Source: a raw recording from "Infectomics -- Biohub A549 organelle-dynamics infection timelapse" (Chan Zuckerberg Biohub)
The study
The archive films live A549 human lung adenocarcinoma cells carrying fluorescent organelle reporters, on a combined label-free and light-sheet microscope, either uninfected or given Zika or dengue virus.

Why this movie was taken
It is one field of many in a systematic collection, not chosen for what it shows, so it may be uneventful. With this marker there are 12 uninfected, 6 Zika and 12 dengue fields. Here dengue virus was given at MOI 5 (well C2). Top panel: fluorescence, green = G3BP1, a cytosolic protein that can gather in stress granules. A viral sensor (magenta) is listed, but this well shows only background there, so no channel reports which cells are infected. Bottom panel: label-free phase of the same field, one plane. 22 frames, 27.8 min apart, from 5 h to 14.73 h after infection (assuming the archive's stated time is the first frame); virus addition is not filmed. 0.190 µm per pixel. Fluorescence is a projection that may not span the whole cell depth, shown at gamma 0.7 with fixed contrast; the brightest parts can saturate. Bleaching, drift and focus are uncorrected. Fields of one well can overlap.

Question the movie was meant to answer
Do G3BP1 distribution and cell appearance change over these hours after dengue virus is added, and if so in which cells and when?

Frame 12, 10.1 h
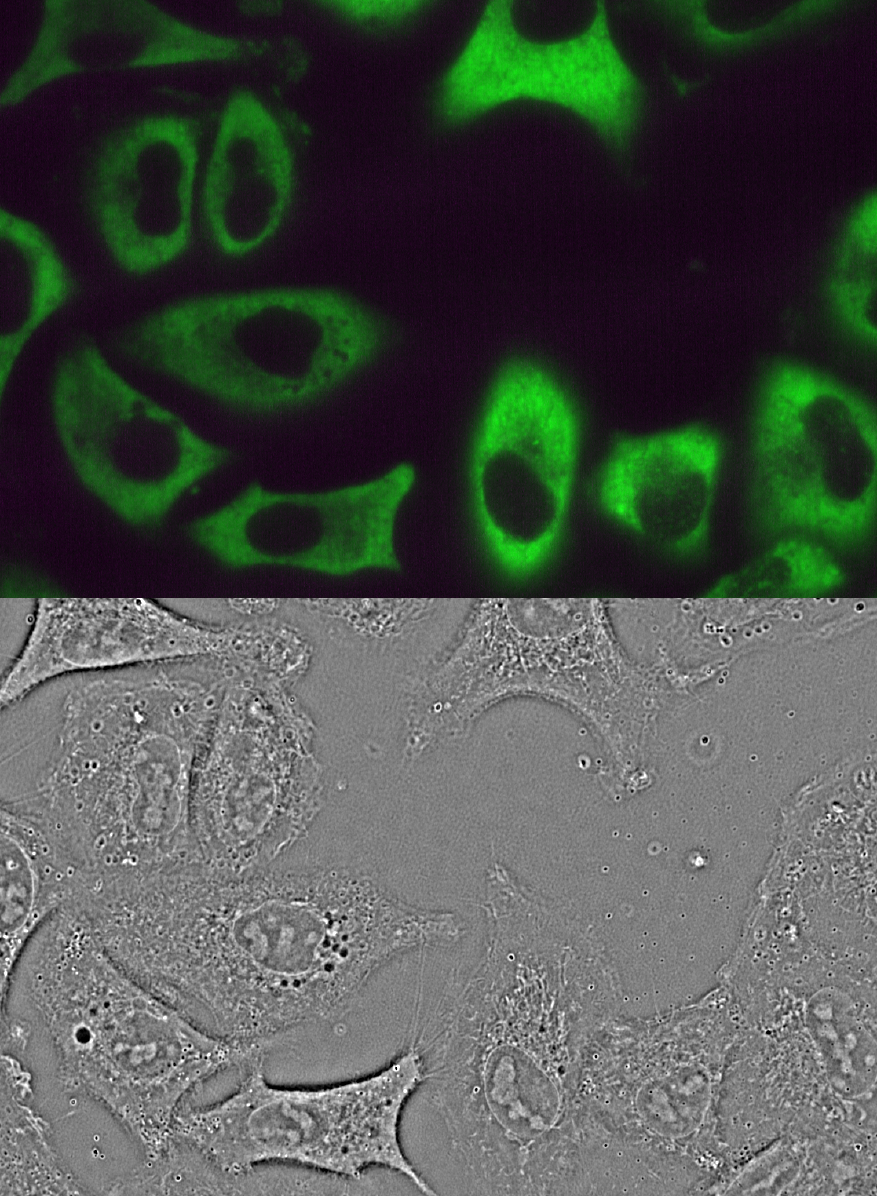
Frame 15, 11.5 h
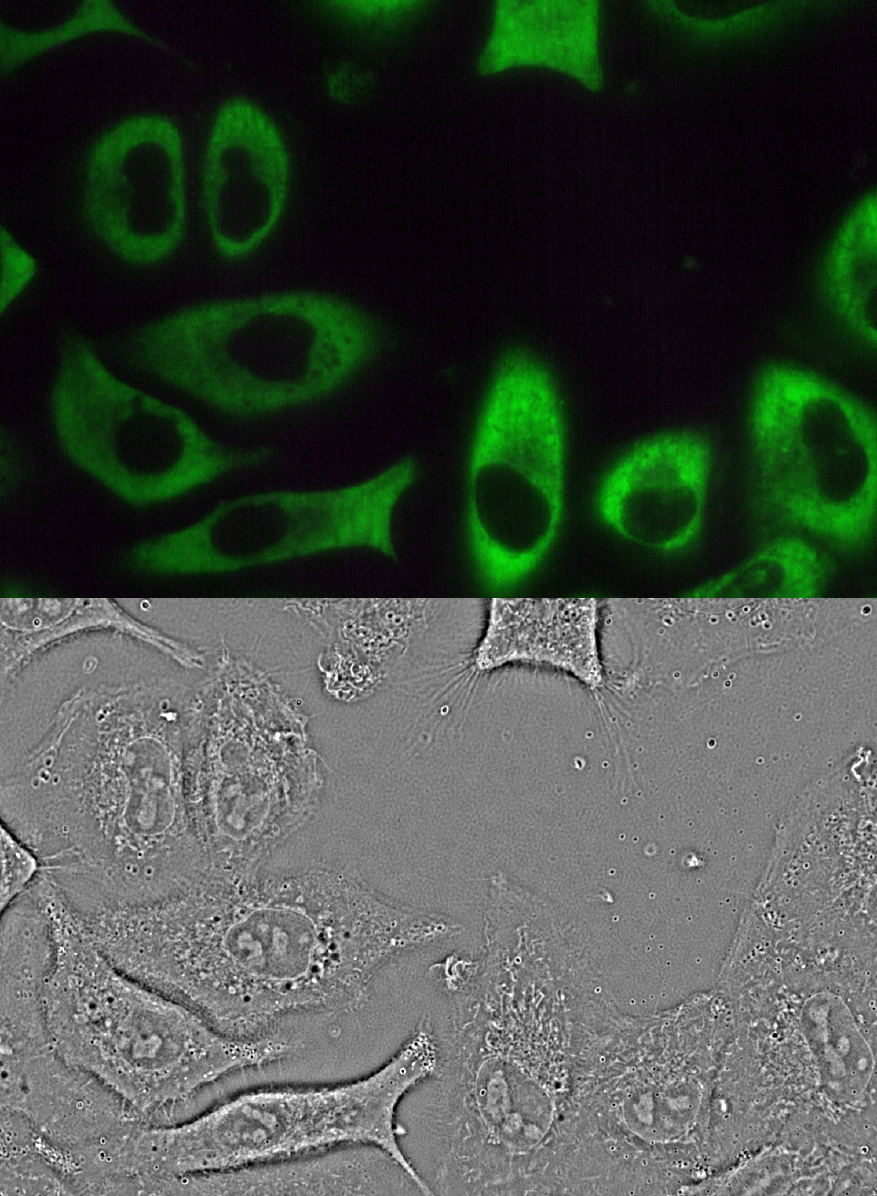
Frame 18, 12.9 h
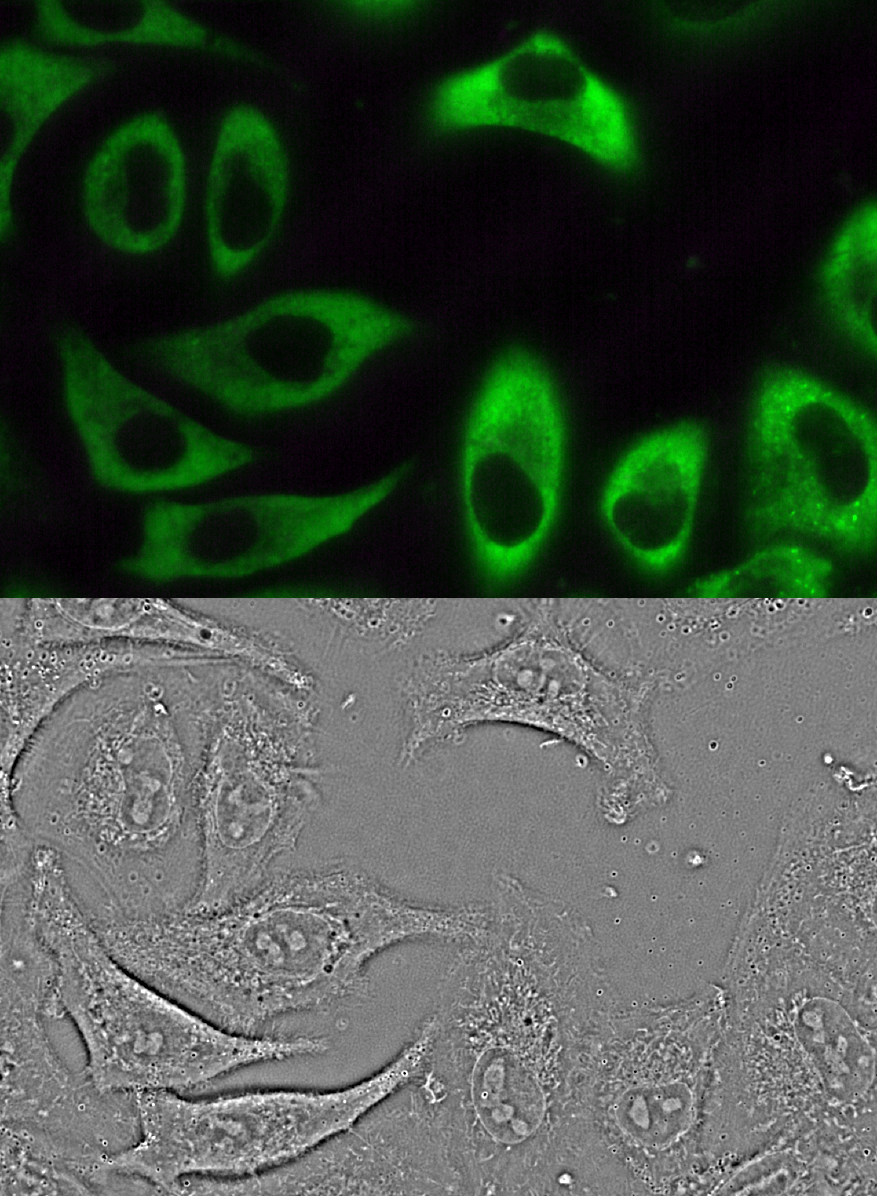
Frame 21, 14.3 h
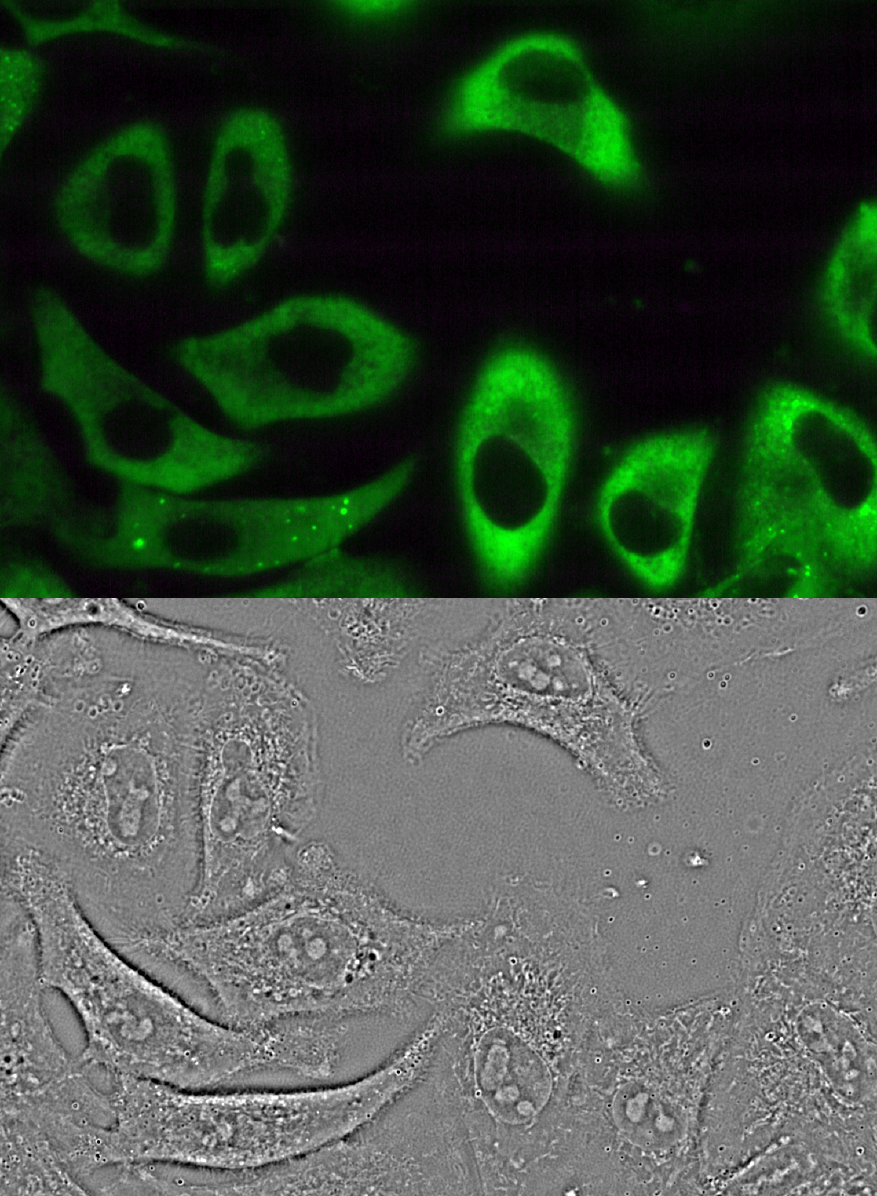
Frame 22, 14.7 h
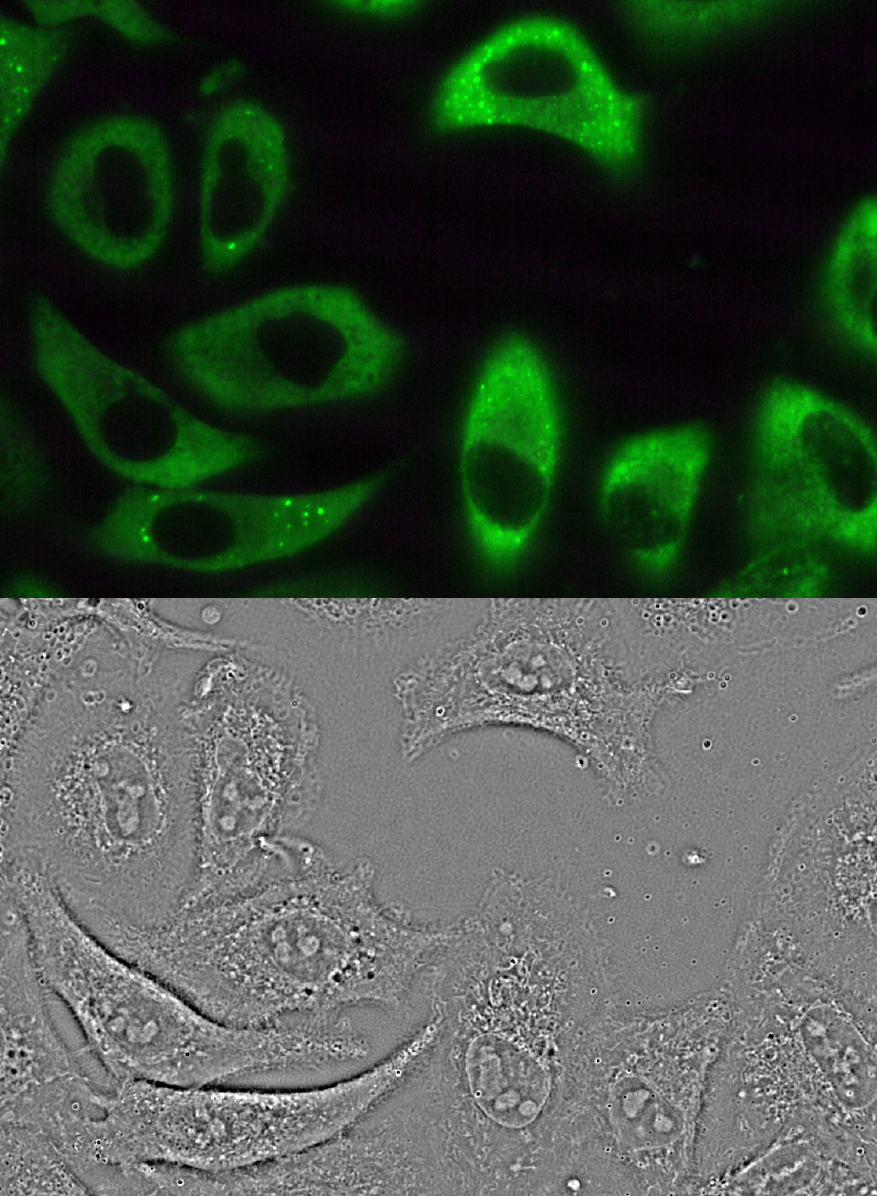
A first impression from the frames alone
Late, staggered condensation of G3BP1 into granules across cells that do not all touch. Frames: cells are smooth until about 12 h. Puncta then appear in the right-hand pair (12.4 to 12.9 h), the lower migrating cell (13.8 h), the left-edge cell (14.3 h) and the upper cell (14.7 h), while the vacuolated and lower-left cells stay diffuse. Onset jumps between separated cells rather than spreading outward from one. Known: flaviviruses often suppress stress granules, so a wave late in the first day is not a given. Inference: the spread of onset times could reflect each cell's own timing of viral RNA sensing. Imaging stress shared by the whole field explains the staggering less well, but well-specific stress is not excluded.

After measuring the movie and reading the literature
Dengue-exposed cells form granules one by one
In one film of lung cells given dengue virus, the stress protein G3BP1 gathered into granules in 7 of 11 examined cells (5 clearly, 2 weakly) at different times between about 12 and 15 hours, and similar granules appeared at that time in 4 or 5 of 13 followed cells in a second dengue well, but whether infection caused them is untested.

Cause is untested: the main movie has no infection marker, and there is no virus-stock control, no uninfected sensor-carrying control and no pathway knockout.

What is seen is solid. G3BP1, normally even in the cytoplasm (established), becomes punctate in 7 of 11 boxed cells, 5 clearly and 2 weakly, one after another from 12.4 to 14.7 h; 4 stay smooth. High-contrast spots rise from 2-5 per frame to 38. Brightness is steady and saturation negligible; a background drop at f13-14 is common to all movies. Separate cells start at different frames, but the first two are neighbours, and spread was not tested formally.

Repeats: another dengue well, C4, shows it clearly, from 4-9 spots to 20-48 in the same hours. A second field of the same well shows it in two cells only; its field count does not rise. Two uninfected fields from one well and one Zika field show no new late wave. However, one uninfected field is noisy (4-17) and one cell there has rim specks from mid-movie. One Zika field without infection readout says nothing about virus specificity.

C4 carries a viral sensor. Four or five of 13 tracked cells gain puncta, shortly after the sensor's nuclear/surround ratio reaches about 1. This looks like per-cell timing, but all 13 cells show a nuclear rise, three others reach that ratio without puncta, and the five with earliest and strongest signal stay smooth. So infection strength does not predict puncta, and bystander signalling is not excluded. The contrast, 0/5 against 4-5/8, is post hoc (p about 0.04-0.10), includes sisters, and relies on an inferred sensor mechanism.

The images are projections that may not span the cell, sampled every 28 min and ending at 14.7 h. Vertical movement could alter onsets, hide puncta in smooth cells, or explain cell A losing them after two frames; it is unlikely to create the whole pattern.

Nearest known: dengue-infected Huh7 had no eIF3B granules, with few sporadic ones cited from earlier work (PMC5225315). In A549, phospho-eIF2alpha rises after 12 h through PKR (PMC10653888), a good match in time; RNase L bodies are an equal candidate by shape (PMC7008361). The remainder as new is the per-cell timing in A549. The archive has no paper.

Next: blind onset scoring in all sensor-carrying fields, faster stacks, stock control in the same row, uninfected sensor cells, PKR and RNase L knockouts, and dsRNA, PABPC1 and eIF3 staining. Equal granule rates in stock-treated cells would refute a dengue cause.

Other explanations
1. Stress from the stock, medium or plate row, unrelated to infection, about 20%. For: both dengue wells start near 12.4-12.9 h; both lie in row C, both comparison wells in row B; no stock control. Against: many neighbours stay smooth and brightness is steady.
2. Bystander or paracrine granules, as in PMC8976915 (abstract), about 15%. For: the five strongest-sensor C4 cells stay smooth. Against: the punctate C4 cells show rising nuclear sensor, but this is weak because all 13 do. Untestable in C2.
3. Light damage or reporter over-expression, about 10%. Against: same imaging in B1 and B2 without a late wave; B1_000000 cells are about as bright; dim and bright cells respond in the main movie. For: an uninfected B1_001000 cell at the right carries peripheral specks from about f12-15 to f22, so punctate G3BP1 signal is not exclusive to dengue wells; these sit at its rim from mid-movie and were not resolved as granules or debris.
4. Projection, focus, display or debris, about 5%. The projection may not span the cell, so puncta may move into or out of it: this could shift onset times, hide puncta in 'smooth' cells and explain the loss in C4 cell A. It is unlikely to make new round puncta across several cells over successive frames beside smooth neighbours, but no raw stack was available.
Inside the main reading, PKR-driven stress granules and RNase L bodies (small, round; PMC7008361) cannot be separated.

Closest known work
Nearest opened: PMC5225315 (Roth 2017, passages). Same: dengue and granules; it found none by eIF3B in DENV-infected Huh7 and says the group earlier saw 'few sporadically oscillating SGs' in such cells. Differs: Huh7, eIF3B. What is left as new is only the A549 G3BP1 timing per cell beside an infection sensor. The earlier paper, PMC3873964, could not be opened, and may hold more.
PMC10653888 (passages): in A549, DENV4 and ZIKV raise PKR-dependent phospho-eIF2alpha after 12 h, peaking at 24 h. Same cells and matching time; no granules in the passages read.
PMC7008361 (passages): small G3BP1 bodies from RNase L in A549 after poly(I:C); similar look, no dengue in the passages read.
PMC13431589 (passages): review, dengue RNA sequesters G3BP1 and others, impairing granules.
Abstracts only: PMC8976915 (bystander granules, calicivirus), PMC8857493 (flavivirus granule disassembly), PMC10830107 (G3BP1 condenses West Nile and Zika RNA).

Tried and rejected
Generic difference-of-Gaussian counter: hundreds of texture hits per frame in every movie and no rise even where puncta are visible; discarded because it misses the visible case. First counter returned no output. Surround-tested counter recovers main and C4 at >0.3 and >0.4, but not C2_000001 at field level. At >0.2 uninfected fields give 16-56 hits per frame from texture. Overlap of main and C2_000001: best strip match 0.59 in one frame, not repeated in the other, against 0.84-0.85 for consecutive frames; phase matching failed its own control, so overlap is neither shown nor excluded. No blind scoring; C4 nuclei were hand-seeded and not all field cells were tracked (an upper-right edge cell with puncta was not).

